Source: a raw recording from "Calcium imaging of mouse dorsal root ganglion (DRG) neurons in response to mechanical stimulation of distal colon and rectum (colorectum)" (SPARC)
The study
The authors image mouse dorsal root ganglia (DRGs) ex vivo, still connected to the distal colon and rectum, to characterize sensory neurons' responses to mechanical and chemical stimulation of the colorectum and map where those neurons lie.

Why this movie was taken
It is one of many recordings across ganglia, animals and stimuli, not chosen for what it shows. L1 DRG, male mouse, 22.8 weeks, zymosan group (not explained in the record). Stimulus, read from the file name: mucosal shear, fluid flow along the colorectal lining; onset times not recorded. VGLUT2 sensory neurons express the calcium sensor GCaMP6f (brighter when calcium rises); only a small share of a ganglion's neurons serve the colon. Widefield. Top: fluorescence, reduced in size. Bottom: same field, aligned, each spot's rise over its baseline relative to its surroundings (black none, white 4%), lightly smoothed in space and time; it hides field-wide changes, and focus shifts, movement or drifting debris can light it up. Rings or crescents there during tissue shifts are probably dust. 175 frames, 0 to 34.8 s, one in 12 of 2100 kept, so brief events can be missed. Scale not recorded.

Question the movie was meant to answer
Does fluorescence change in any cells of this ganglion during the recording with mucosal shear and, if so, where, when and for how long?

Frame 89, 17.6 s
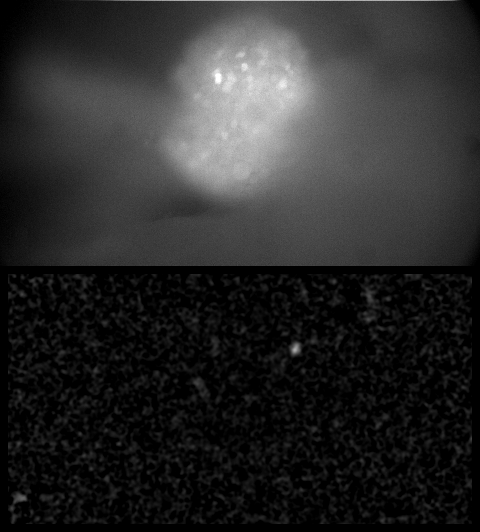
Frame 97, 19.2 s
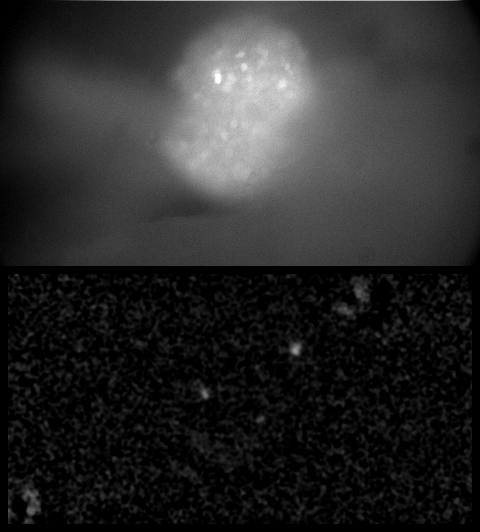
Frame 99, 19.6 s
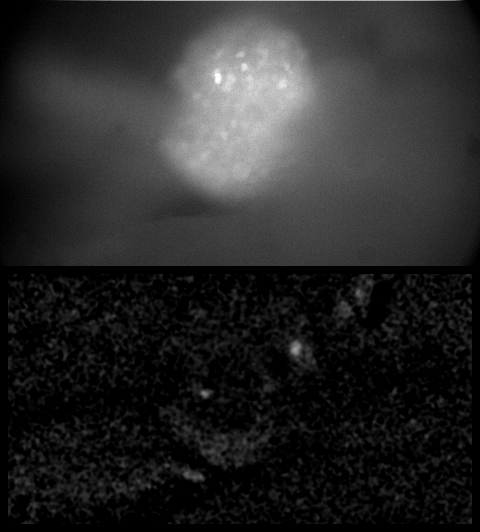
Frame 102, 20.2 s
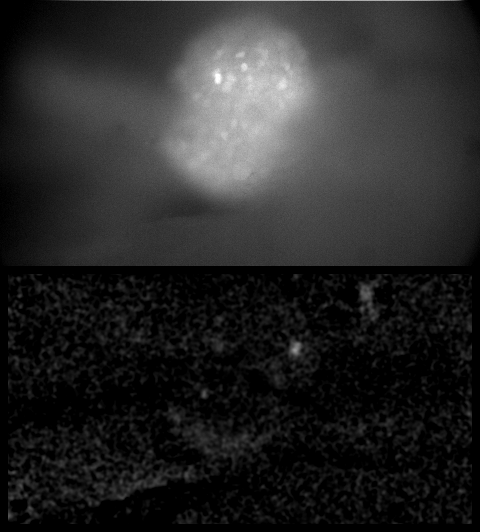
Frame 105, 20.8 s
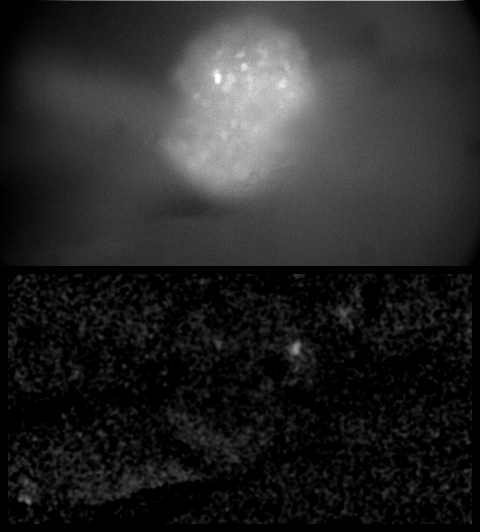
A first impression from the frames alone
One neuron fires in separate bursts that escalate, with its largest response still rising at the end. Seen: a fixed, compact, round soma, inconspicuous at rest, brightens weakly near 16.4 and 19 s. It responds more strongly at 21-24, 24.6-26.5 and 29.5-32.4 s, then reloads from about 32.6 s. By the notes' measurements it gains about 7% on its surroundings at 21.6 s, roughly 10% at 30.4 s and about 21% at 34.8 s, when it stands out in the raw fluorescence. Neighbours stay equally sharp and still. Established: spike trains load the soma faster than it clears calcium, giving summed GCaMP6f signals. Inference: growth across bursts, instead of the decline expected from simple adaptation, could mean increasing flow, rising excitability (possibly related to the zymosan group) or spontaneous bursting. The intervals are irregular, about 2-5 s, so a regular pump rhythm is not obvious.

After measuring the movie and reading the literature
Sensory neuron fires uneven bursts during flow recordings
One sensory nerve cell fired in separate bursts that mostly grew during one gut-flow recording, but what is probably the same cell did not show growing bursts in the only other flow recording of that ganglion, so the growth looks like ordinary variation and no cause has been shown.

Two gaps come first. There is no valve log and no recording without flow, so nothing here proves that flow caused the firing. Ongoing activity is also common in this ganglion: in the other shear recording, 5 of 8 active cells had already fired before the presumed start of flow.

The signal itself is real. One soma near the lower margin is indistinguishable from its surroundings for 16 s and then brightens six times, with peaks of 3.8, 2.6, 7.2, 8.6, 9.1 and 19.9%. The last is still at its maximum when the file ends. Random spots reach about 1%. The soma stays put, its main bursts decay with a time constant of 0.86 s, and its raw pixels are not saturated. Skipping frames could lower a peak by about a fifth, not create this range. Dimming of the field overlaps some earlier bursts but not the last three.

Growth is less tidy than the title says. Fourteen of 15 pairs of bursts increase, but the second is smaller than the first, bursts three to five nearly plateau, and the last stands out mainly through sustained firing. A trend chosen after looking at one sweep needs a repeat.

The one available repeat does not show it. Landmarks place this cell at (253,178) in a second shear recording at another depth, where an active soma peaks. It begins at about 22 s and peaks at 6.3, 6.0, 4.1 and 5.0%, with 1 of 6 pairs increasing. Identity across depths is likely, not proven. The same place is silent in 2 of 2 probable-distension recordings, where an artificial 3% spot would have been detected. Another cell in this ganglion shows weakly increasing events in distension but not in the second shear movie, so increasing order comes and goes.

The simplest reading is a neuron of the known mucosal type, responding to flow and not to stretch. This laboratory has named that class and described summation of GCaMP6f signals in DRG neurons. Firing starts 11 and 17 s after a tissue jolt that I infer is flow onset, so spontaneous bursting remains a serious rival. A second cell active near 16-22 s, and dimming from about 16 s, allow a shared mechanical event.

Rising excitability and a zymosan effect are untested: this is one cell in one treated animal, and the saline recording opened had no clear responder. The first reader was right about the signal, about summation and in keeping spontaneous bursting open; the growth is best treated as variation between trials. Full-rate traces, valve times, more repeats and a no-flow control would decide.

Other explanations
1. Spontaneous bursting unrelated to flow (about 25%). For: late, variable onset; irregular gaps; 5 of 8 active somata in the other shear movie and 2 of 6 in the distension movies are active before 5.2 s. Against: this cell is active in 2 of 2 shear movies and 0 of 2 distension movies and is quiet for the first 16-22 s of both. Four recordings cannot exclude it.
2. Flow change, contraction or debris acting on the receptive field (a variant of the best explanation, not separable). For: dimming begins near 16 s, and a second main-movie soma at (204,127) crosses 2% at 16.2, 19.2 and 21.4 s (2.0, 3.1, 3.9%), close to this cell's first three clear onsets. This may be shared drive or partly movement. Against: that soma is not active in the last two bursts, which have no comparable movement.
3. True recruitment or sensitization during flow (about 6%). For: 14 of 15 pairs increase. Against: 1 of 6 pairs in the other shear trial; near-plateau of bursts 3-5. The soma at (204,127) maps to an active soma that rises weakly in distension (2.5, 2.8, 4.2, 4.4%) but not in shear (2.0, 5.6, 4.8, 2.9, 2.4%), so an increasing order is neither stable nor specific to shear.
4. Zymosan hyperexcitability (about 3%). Untested: one zymosan animal, and the saline movie had no clear responder.
5. Movement, focus, illumination or sampling artefact (about 1%). Four neighbours stay within about 1.3%.
6. The Lyr2 soma is another neuron (about 5-10%, overlapping the others). Then growth is untested rather than contradicted.

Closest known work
PMC7991386 (opened; nearest): same laboratory, preparation, sensor, stimulus and neuron class, and summation above 0.5 Hz. Differs: no burst-by-burst growth in the passages read. Left as new: only the order of burst sizes in one trial, which did not repeat.
PMC6513768 (opened): L5-S1 ganglia with the same shear. Mentions a typical shear response (Figure 3C), summation above 0.5 Hz, fluorescence return in 1-2 s, and that fluorescence size is a less robust measure than spike timing (said about comparing neurons). Differs: lumbosacral ganglia, no escalation in the passages read.
PMC5739434 and PMC5550413 (abstracts only): bladder afferent firing related to transient contractions in rats; an analogy only.

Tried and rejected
Movement, focus or dimming as the source (neighbours flat). Saturation of the top panel (none). Growth from ROI or ratio choice (same order). Growth from frame skipping (at most about 21% per peak). Growth from uncleared calcium (bursts 3-5 start near baseline, the last from about 2%). The two shear files as simultaneous planes (dimming, jolt shape and burst timing differ). Silence in distension as poor sensitivity (artificial spot recovered). Escalation in the other shear trial (absent). Saline shear movie as a control (no clear responder and no jolt).

